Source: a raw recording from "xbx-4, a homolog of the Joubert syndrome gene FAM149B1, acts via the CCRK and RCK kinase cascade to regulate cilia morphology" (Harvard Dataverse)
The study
The authors study XBX-4, the worm homolog of the Joubert syndrome protein FAM149B1, in sensory cilia. They film GFP-tagged XBX-4 in wild-type worms and in dyf-18 mutants (DYF-18 is the worm CCRK kinase), in amphid, phasmid and AWA cilia, to make kymographs and measure particle velocities.

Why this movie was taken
It is one of many recordings in the collection, here the head of a live dyf-18 mutant at the amphid cilia. All recordings were deposited, including ones filed as not moving or discarded, so particle movement should not be assumed. Grey is XBX-4::GFP, expressed from the xbx-4 promoter (promoter and tag order inferred from the file name); dendrites and tissue autofluorescence may also show. Single plane, one channel, 512 x 512 px at 0.133 µm per pixel; 80 frames, 0.301 s apart, 0 to 23.8 s. No stimulus is recorded; age, immobilisation and orientation are unknown. Fixed contrast, gamma 0.5, so bright spots may clip; no bleach correction. The stack was probably motion-aligned, so shifting black edges and whole-image jumps or rotations can be artefacts.

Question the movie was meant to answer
Where is XBX-4::GFP in amphid cilia of a dyf-18 mutant, and do any particles move along them, and how fast?

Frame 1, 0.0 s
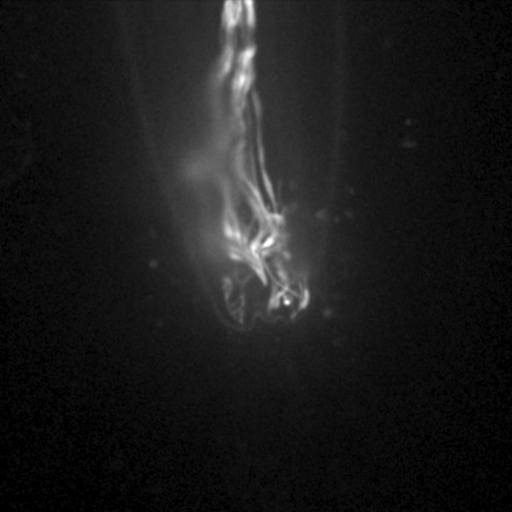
The system is the sensory tip of the worm's head. Amphid neurons send dendrites forward from cell bodies behind the field, and each ends in cilia near the nose. In wild type, channel cilia bundle toward a pore made by sheath and socket glia. Their axonemes, doublet microtubules in the middle segment and singlets distally, carry intraflagellar transport (IFT): kinesin-II and OSM-3 run outward, dynein back. DYF-18/CCRK is a kinase whose loss lengthens cilia in other work (PMC9391949). The experiment asks whether XBX-4::GFP still enters cilia without it, and whether it travels as particles.

Here XBX-4::GFP is not confined to cilia: it fills the dendrites strongly as they run down the head. The dendrites end in brighter swellings about 10 to 14 µm behind the nose tip. Transition zones of wild-type channel cilia lie about 9 to 13 µm back (PMC3965213), so these are probably ciliary bases. From them, tapered processes converge over about 5 µm, plausibly the bundled amphid cilia. The bundle stops nearly 6 µm short of the nose tip, so either the distal cilia leave the focal plane or XBX-4 is mainly in the proximal part. Thinner labelled endings in the lips, with one intense spot, may belong to labial or cephalic neurons, or to displaced cilia. XBX-4 therefore seems able to reach the ciliary region without DYF-18, but overlapping processes and a single plane prevent judging cilium length, and one frame cannot show transport.

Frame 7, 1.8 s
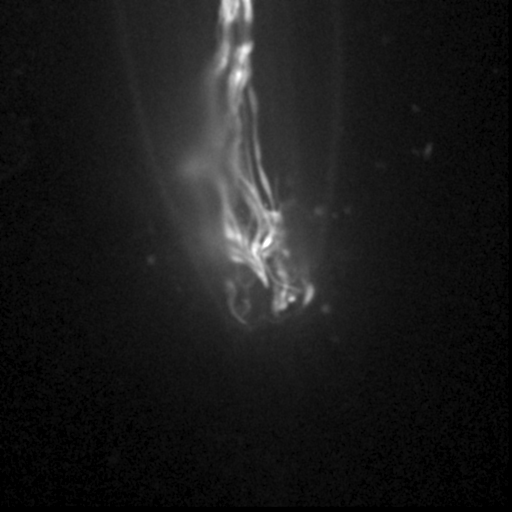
The nose bends and pushes forward, carrying the labelled endings with it, while XBX-4::GFP keeps the same arrangement inside them. For about the first second the dendrites, presumed ciliary bases and tapered bundle hardly move, and most of the signal looks like a standing pool. In wild-type cilia IFT runs at about 0.75 µm/s along the middle segment and 1.2 µm/s distally, and kinesin-II alone at about 0.5 µm/s (PMC3112216), so a particle could cover about 0.7 to 1.1 µm in this time. None can be followed along the bundle here, but faint particles could be hidden by the crowded, bright processes.

The advance then begins, and most of the sideways swing comes in the last frame. By 1.8 s, relative to nearly fixed specks outside the worm, the lips and the amphid bundle tip have moved about 0.8 to 1.2 µm, the presumed bases about 0.5 µm and the dendrites only about 0.2 µm. The intense lip spot moves along with its neighbours, so this is tissue motion rather than transport. A twitch of head muscle or a pharyngeal movement probably drives it, also tilting the lips in focus, which would explain the altered endings on the opposite lip.

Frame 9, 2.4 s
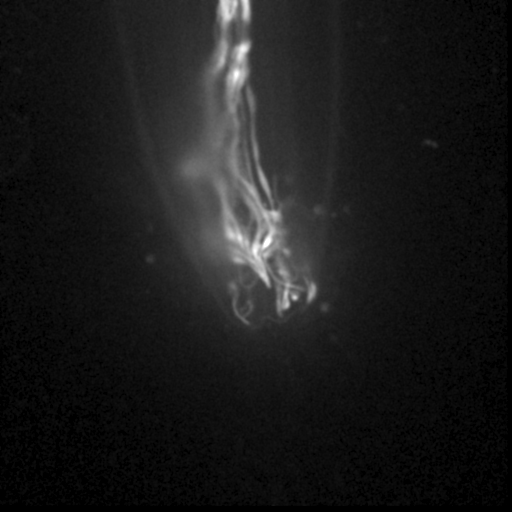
The nose tip is still being deformed while XBX-4::GFP keeps its arrangement within the amphid endings. The tapered bundle's tip and the lip endings swing together by roughly 0.3 to 0.5 µm, whereas the presumed ciliary bases hardly move and the dendrites drift slightly the other way. This looks like slight bending or rotation of the head, probably a continuation of the muscle or pharyngeal twitch, though realignment may contribute. The lips have also tilted in depth, so the hooked endings on the lip away from the intense spot sharpen and a faint thread between the lips becomes clearer. These probably come into focus rather than gain XBX-4.

IFT would cover about 0.3 to 0.7 µm in this interval, so tissue motion alone could mimic a moving particle. No spot advances along the bundle relative to its neighbours. The specks that tumble and change place lie outside the cuticle, so they are probably bacteria or debris, not ciliary cargo.

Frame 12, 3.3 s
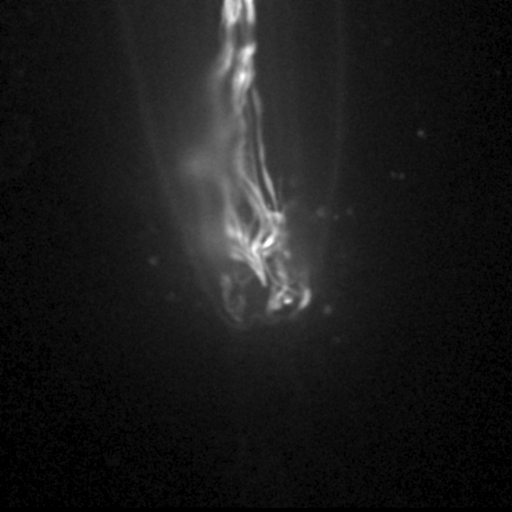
The nose swings back the way it came, so XBX-4::GFP is being carried by tissue rather than transported. The first bend reaches its limit at 2.7 s, the lip endings blur at 3.0 s as the return begins, and by 3.3 s most of the deflection has been undone. Nearly fixed specks outside the worm shift together by about 0.4 µm, which is probably realignment. Relative to them, the lips swing about 1.2 to 1.6 µm toward the lip with the hooked endings, the amphid bundle tip slightly under 1 µm, and the presumed ciliary bases slip back about 0.4 to 0.6 µm. The dendrites lean about 0.4 µm the opposite way. The head therefore seems to pivot near or just behind the ciliary bases, probably as head muscle relaxes or its antagonist contracts, though the pharynx may also pull on the lips.

The hooked lip endings and the thread between the lips fade as they tilt out of focus or smear, not necessarily because they lose XBX-4. The amphid pool keeps its pattern, and no spot travels along the bundle, but motion this large could hide IFT.

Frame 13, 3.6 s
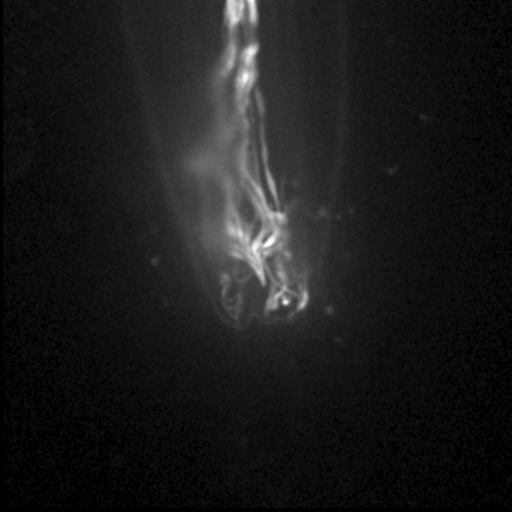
The lips regain focus as the nose makes a smaller movement, and their XBX-4::GFP returns with them. The hooked endings, the thread between the lips and the intense lip spot are all crisper than at 3.3 s. This rapid recovery supports the earlier reading that they had faded through tilt or motion blur rather than protein loss. Binding or delivery would be unlikely to restore a whole set of endings together within 0.3 s.

Relative to nearly stationary specks outside the worm, the lips move about 0.6 µm and the amphid bundle tip roughly 0.3 µm, while the dendrites hardly shift. The graded displacement again fits bending near the presumed ciliary bases, probably driven by head muscle or the pharynx.

XBX-4 keeps the same pattern in dendrites, bases and bundle. IFT would cover only about 0.15 to 0.4 µm here, comparable to the tissue motion, so the absence of a visible moving spot does not exclude transport.

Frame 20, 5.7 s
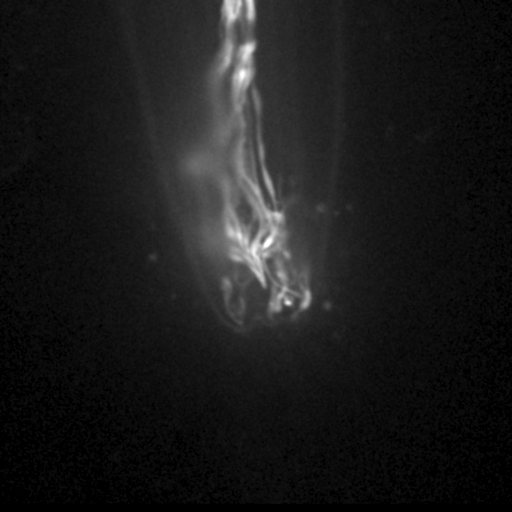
For a little over 1 s the nose rests, giving the clearest view so far of XBX-4::GFP, and the protein behaves as a standing pool. From 3.9 to 5.1 s the dendrites, presumed ciliary bases, tapered bundle and lip endings barely change. IFT at wild-type speeds would cover about 0.9 to 1.4 µm in that time, a fair part of the bundle, yet no distinct spot can be followed along it. Thickenings in the slender dendrite beside the main bundle also stay put, so they are probably varicosities or crossings rather than cargo. This strengthens the case that most XBX-4 here is not visibly moving, though dim particles could still be hidden.

After 5.1 s the nose bends again, in the same direction as the first time. By 5.7 s, relative to specks outside the worm, the lips have moved about 0.8 to 1.1 µm and the bundle tip about 0.8 µm, sideways away from the hooked-ending lip and forward. The bases move about 0.4 µm and the dendrites less. This suggests bending plus a slight advance of the head, probably muscle-driven. The hooked lip endings and intense spot blur together, which fits tilt or motion blur better than protein loss.

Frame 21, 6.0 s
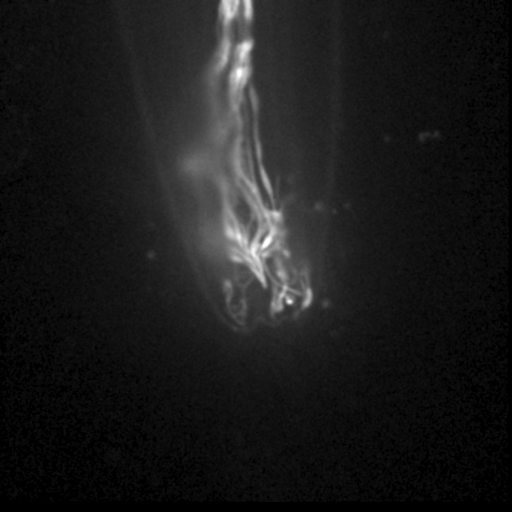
The nose keeps bending at almost the same speed, and XBX-4::GFP again keeps its place within the cells. Relative to specks outside the worm, the lips move roughly 0.5 to 0.6 µm and the amphid bundle tip about 0.4 µm, away from the hooked-ending lip and forward. The presumed ciliary bases shift about 0.2 µm forward, while the dendrites behind them lean only about 0.1 µm to the opposite side. This again fits bending about a pivot behind the bases plus a slight advance, probably driven by head muscle.

The hooked lip endings and the intense lip spot sharpen together although the nose is still moving, which fits a return toward the focal plane or an exposure that fell between jerks better than lost and restored protein.

The brightest base and the varicosities of the slender dendrite keep their positions relative to their neighbours. No spot separates from this standing pool, but one frame of IFT (about 0.15 to 0.4 µm) would be no larger than the tissue motion, so slow or dim particles remain possible.

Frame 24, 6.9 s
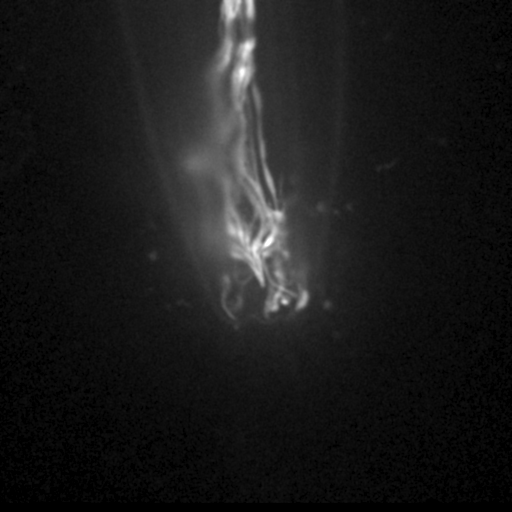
The nose completes its second bend and swings back, carrying XBX-4::GFP with the tissue. The bend reaches its limit at 6.3 s, with the endings crisp; the lip endings smear at 6.6 s and are displaced by 6.9 s, the same blur-then-shift sequence as near 3 s. Relative to specks outside the worm, the lips return about 1.1 to 1.2 µm from that limit toward the hooked-ending side, and the amphid bundle tip about 0.7 µm. The presumed ciliary bases and dendrites slip back about 0.2 to 0.3 µm, the dendrites also leaning slightly the opposite way. So the head probably unbends and retracts a little, reversing the earlier advance, driven by head muscle or the pharynx.

Fine processes in both lips fade while the outer hooked ending stays sharp, which suggests uneven tilt through focus rather than protein loss. The brightest base and the slender dendrite's varicosities hold their places among their neighbours, and no spot advances along the bundle. The pool still looks static, though dim IFT particles could be missed.

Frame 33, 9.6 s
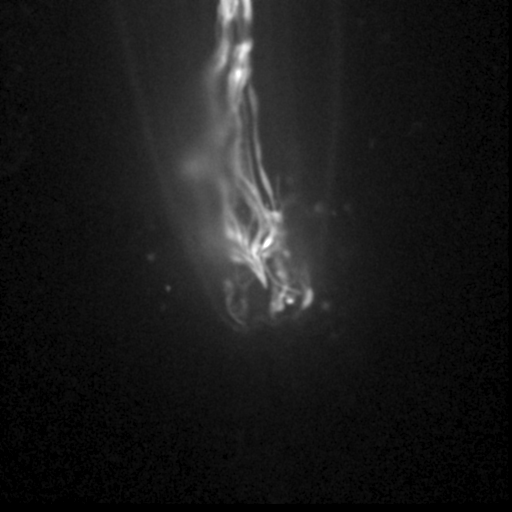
The nose rests for about 1.5 s before bending again, and during the rest XBX-4::GFP once more behaves as a standing pool. From 7.2 to 8.7 s the dendrites, presumed ciliary bases and tapered bundle hold the same pattern. IFT at wild-type speeds would cover about 1.1 to 1.8 µm in that time, up to a third of the bundle, yet no spot can be followed along it. A second quiet period without a visible particle makes abundant, bright XBX-4 trains unlikely here, though dim or closely packed cargo could still be hidden.

Between 9.0 and 9.6 s the lips swing about 1 µm relative to specks outside the worm, away from the hooked-ending lip, and the bundle tip about 0.7 µm. The bases barely move and the dendrites lean roughly 0.3 µm the opposite way, the same pivot as before. This is the third bout of bending in the same direction, and the bouts have begun almost 4 s apart, near 1, 5 and 9 s. That hints at a slow motor rhythm in head muscle or pharynx of a live animal, though three bouts are few. Endings in the lip away from the intense spot soften, probably through tilt rather than XBX-4 loss.

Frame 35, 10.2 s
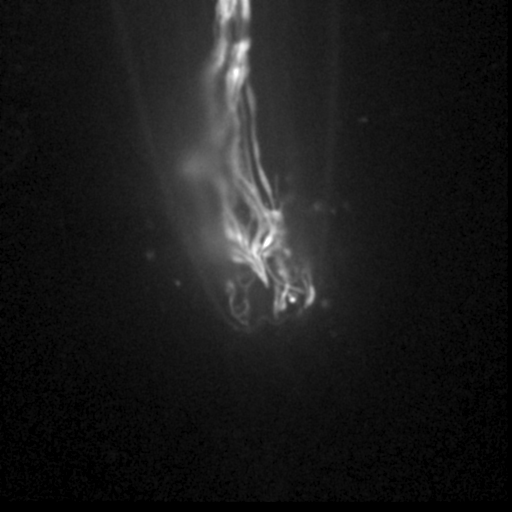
The bend is slowing toward its limit, and the lip endings come back into focus with their XBX-4::GFP unchanged. The looped ending and fine thread in the lip away from the intense spot are crisper by 9.9 s and stay so at 10.2 s. This supports the earlier reading that they softened at 9.6 s through tilt or motion blur, not protein loss.

Relative to the steadier specks outside the worm, the lips swing about 0.5 µm and the bundle tip 0.3 to 0.4 µm, mostly by 9.9 s. The presumed ciliary bases move about 0.2 µm and the dendrites lean only about 0.1 µm the other way, again consistent with bending near or behind the bases, probably as head muscle or the pharynx finishes its movement.

The brightest base and the slender dendrite's varicosities keep their places among their neighbours, and no spot advances along the bundle. IFT at wild-type speeds would cover only 0.5 to 0.7 µm here, close to the tissue motion, so this interval adds little evidence against transport.

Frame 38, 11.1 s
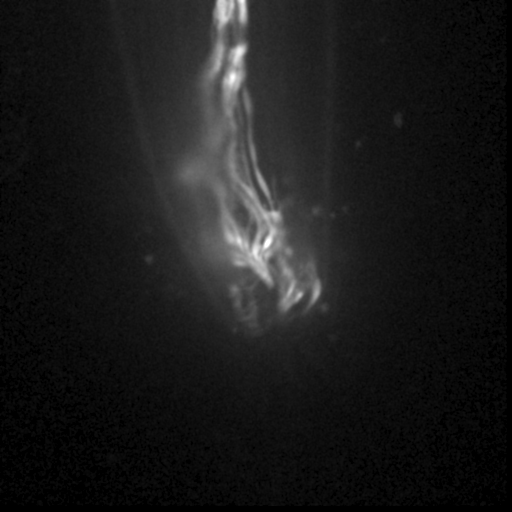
The nose pauses briefly while still bent, and then a fast twitch carries the XBX-4::GFP-labelled endings further the same way and slightly back. Unlike the first two bends, this one is not released before the next movement adds to it. The endings hold their form until 10.8 s. By 11.1 s, relative to nearly fixed specks outside the worm, the lips have moved about 0.9 to 1.2 µm and the amphid bundle tip roughly 0.7 µm. The presumed ciliary bases slip back about 0.3 to 0.4 µm, and the dendrites lean about 0.3 µm the other way. This repeats the pivot near the bases, with a small retraction, probably from head muscle or the pharynx.

The intense lip spot and neighbouring endings are drawn into parallel streaks along the direction of travel, while the bases stay sharp. This favours motion during the exposure over tilt as the main cause of this blur, and gives no reason to infer protein loss.

The brightest base and the slender dendrite's varicosities keep their places among their neighbours. No spot advances along the bundle, but the twitch exceeds the roughly 0.15 to 0.4 µm that IFT would cover per frame, so this is weak evidence against transport.

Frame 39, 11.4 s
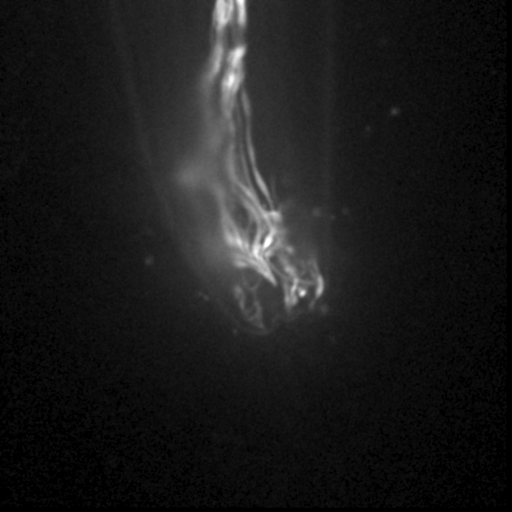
The nose is still swinging the same way, but more slowly, and the lip endings regain their fine structure with XBX-4::GFP still in place. The streak at the intense lip spot collapses back into a compact point, and the neighbouring endings separate into thin, curved processes. This rapid recovery strengthens the reading that the 11.1 s smear came mainly from motion during the exposure. The looped ending in the opposite lip also sharpens, though a small change in tilt could contribute there.

Relative to nearly fixed specks outside the worm, the lips and amphid bundle tip move about 0.5 to 0.8 µm, sideways and back. The presumed ciliary bases slip back about 0.3 µm, and the dendrites lean about 0.2 µm the other way, again fitting a pivot near the bases with a slight retraction. The lips now stand about 2.5 µm to the side of where they began, the largest bend so far, probably under sustained head-muscle or pharyngeal pull.

The brightest base keeps its place among its neighbours and no spot advances along the bundle, but one frame of IFT would be no larger than this tissue motion.

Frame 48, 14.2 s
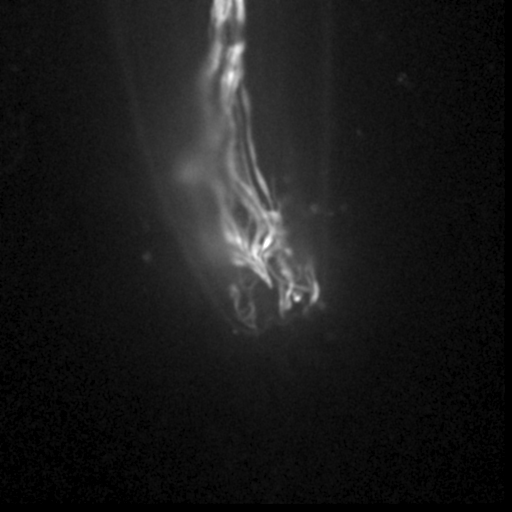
The nose holds its largest bend for more than 1 s and then begins to unbend while pushing forward, and in both phases XBX-4::GFP behaves as a standing pool carried by its cells. The swing ends by 11.7 s with the lips almost 3 µm to the side of their starting place. From then to 12.9 s the dendrites, presumed ciliary bases, tapered bundle and lip endings barely change. IFT at wild-type speeds would cover about 0.9 to 1.4 µm in that time, yet no spot can be followed along the bundle. This third quiet period again argues against abundant, bright XBX-4 trains, but not against dim or crowded ones.

The movement then combines an advance with a return toward the hooked-ending lip. Relative to nearly fixed specks outside the worm, the lips move back sideways by about 0.7 to 0.8 µm and forward by 0.7 to 1.4 µm, the bundle tip about 0.9 µm and the bases about 0.8 µm forward, with less movement in the dendrites. The nose therefore probably extends as it unbends, through body-wall or pharyngeal muscle. The loop in the lip away from the intense spot changes outline but stays sharp, which fits a slight roll with no loss of XBX-4.

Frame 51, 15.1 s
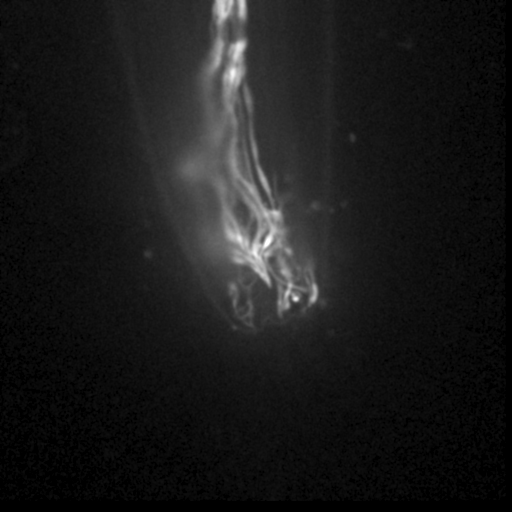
The nose finishes this step of unbending and settles, and XBX-4::GFP stays in the same compartments. Relative to the steadier specks outside the worm, the lips and bundle tip move by only about 0.3 to 0.5 µm, forward and toward the hooked-ending lip in similar measure, and the presumed ciliary bases about 0.2 µm. The steps shrink from frame to frame, so the movement is probably tailing off as muscle activity subsides, leaving the head still partly bent. The lip endings and the loop stay sharp, so the focus is steady and nothing suggests newly delivered protein.

The brightest base, the forked bundle and the slender dendrite's varicosities hold their positions relative to one another. IFT at wild-type speeds would cover about 0.7 to 1.1 µm in this time, yet no spot advances along the bundle. This agrees with a standing pool, though the interval is short and dim or crowded cargo could still be missed. The specks that travel and tumble are outside the cuticle.

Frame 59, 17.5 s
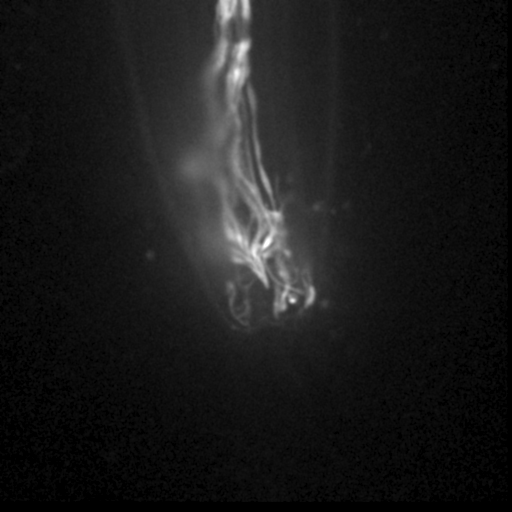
The nose rests for almost 2 s and then resumes its return toward the hooked-ending lip, with XBX-4::GFP acting as a standing pool in both phases. From 15.1 to 16.9 s, the stillest stretch so far, the dendrites, brightest presumed ciliary base, forked bundle and slender dendrite's varicosities hold their pattern. IFT at wild-type speeds would cover about 1.3 to 2.2 µm in that time, yet no spot can be followed along the bundle. This fourth quiet period adds to the case against abundant, bright XBX-4 trains, but dim or tightly packed cargo remains possible.

By 17.5 s, relative to nearly fixed specks outside the worm, the lips have swung about 0.7 µm, the bundle tip about 0.5 µm and the bases roughly 0.3 µm. The dendrites lean about 0.2 to 0.3 µm the other way, so this time the pivot seems to lie slightly behind the bases. Head muscle or the pharynx probably drives it, and the bout again starts about 4 s after the previous one. The looped ending in the lip away from the intense spot softens, more likely from tilt or motion blur than from XBX-4 loss.

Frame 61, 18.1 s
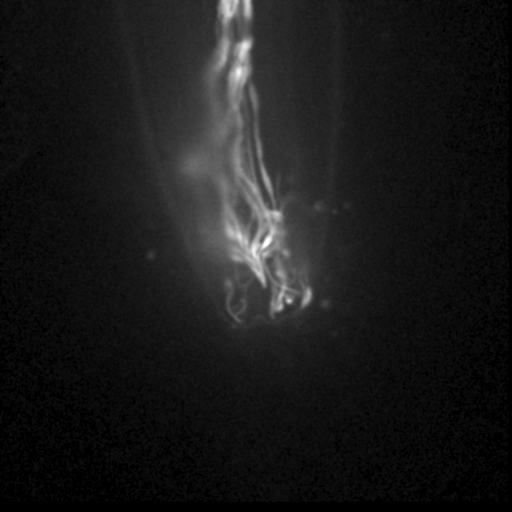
The nose is finishing its sideways bend more slowly than in the earlier twitches, and XBX-4::GFP stays with the cells that contain it. Relative to nearly fixed specks outside the worm, the lips shift about 0.5 µm and the amphid bundle tip about 0.3 µm, spread over both frames. The presumed ciliary bases hardly move and the dendrites lean about 0.2 µm the other way, so the pivot is again close to the bases, probably as head muscle or the pharynx completes its movement.

The two lips change differently: the outer hooked ending sharpens and separates from its inner branch, while the intense spot in the opposite lip becomes dimmer and less compact. With so little motion, a slight roll or tilt through focus explains this better than blur, and there is no need to invoke XBX-4 moving between endings.

The brightest base keeps its place and no spot advances along the bundle, though IFT would cover only about 0.3 to 0.7 µm here.

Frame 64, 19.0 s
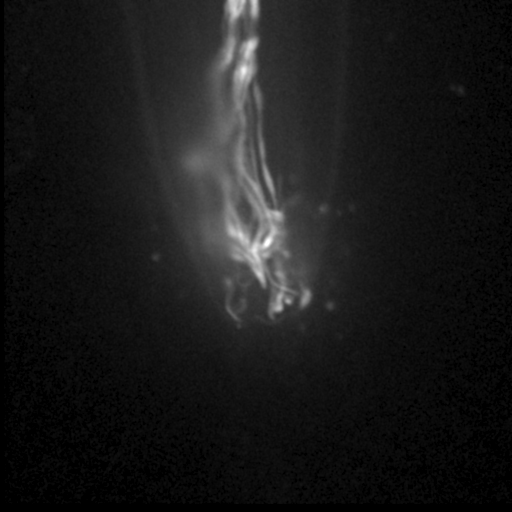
The nose slows until about 18.7 s, then bends further in the same direction and seems to pull back slightly, with XBX-4::GFP carried by its cells. Relative to nearly fixed specks outside the worm, the lips, amphid bundle tip and presumed ciliary bases all move about 0.6 to 0.8 µm, more than half of it in the last 0.3 s, swinging toward the hooked-ending lip and slightly backward. The dendrites slip back too, by roughly 0.4 µm, but hardly swing with them. The bases are therefore no longer near the pivot, which now seems to lie behind them, as at 17.5 s. Head muscle pulling the nose back probably drives this, possibly with the pharynx.

The hooked ending's inner branch and the finer processes in both lips soften together, again better explained by motion blur or tilt than by XBX-4 loss. The brightest base and the slender dendrite's varicosities hold their relative positions. No spot advances along the bundle, though IFT would cover only about 0.45 to 1.1 µm here, comparable to the tissue motion.

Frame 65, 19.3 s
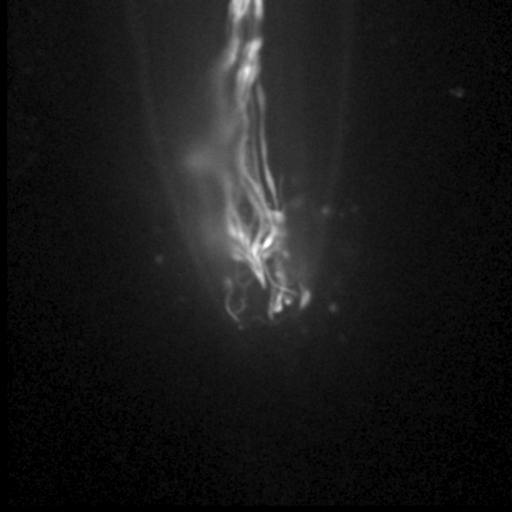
The nose keeps bending and retracting at full speed, and XBX-4::GFP stays in place within the cells. Relative to nearly fixed specks outside the worm, the lips, amphid bundle tip and presumed ciliary bases all move about 0.4 to 0.5 µm toward the hooked-ending lip and slightly backward, as much as in the frame before. The dendrites well behind them slip back about 0.3 µm and lean slightly the other way. The front of the head therefore still swings almost as one piece about a point behind the bases, probably under continued head-muscle contraction. The lips have now passed their starting place, so the large bend held near 12 s has been fully undone.

The hooked ending's inner branch and the fine processes of the opposite lip sharpen together, which supports motion blur or tilt rather than XBX-4 loss at 19.0 s.

The brightest base, bundle and slender dendrite's varicosities keep their relative positions. No spot advances along the bundle, but IFT would cover only about 0.15 to 0.4 µm here, so this adds little evidence against transport.

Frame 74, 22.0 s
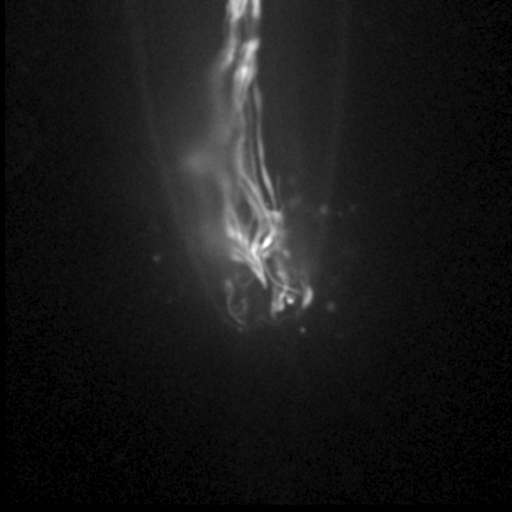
The nose settles, rests for nearly 2 s and then starts to swing back the other way, while XBX-4::GFP stays in its standing pool. From 19.6 to 21.4 s, apart from a slow creep of the lips near the end, the dendrites, presumed ciliary bases, forked bundle and slender dendrite's varicosities hold their pattern. IFT at wild-type speeds would cover roughly 1.3 to 2.2 µm in that time, yet no spot can be followed along the bundle. This quiet period is about as long as the one near 16 s and strengthens the case against abundant, bright XBX-4 trains, though dim or crowded cargo could still escape detection.

By 22.0 s, relative to nearly fixed specks outside the worm, the lips have moved roughly 0.8 µm from their resting place, away from the hooked-ending side, the bundle tip about 0.6 µm and the bases about 0.5 µm. The dendrites shift about 0.3 µm, so the head probably unbends as muscle activity changes. The hooked ending dims while the intense spot opposite brightens slightly, which fits motion blur or a small roll through focus rather than XBX-4 redistribution.

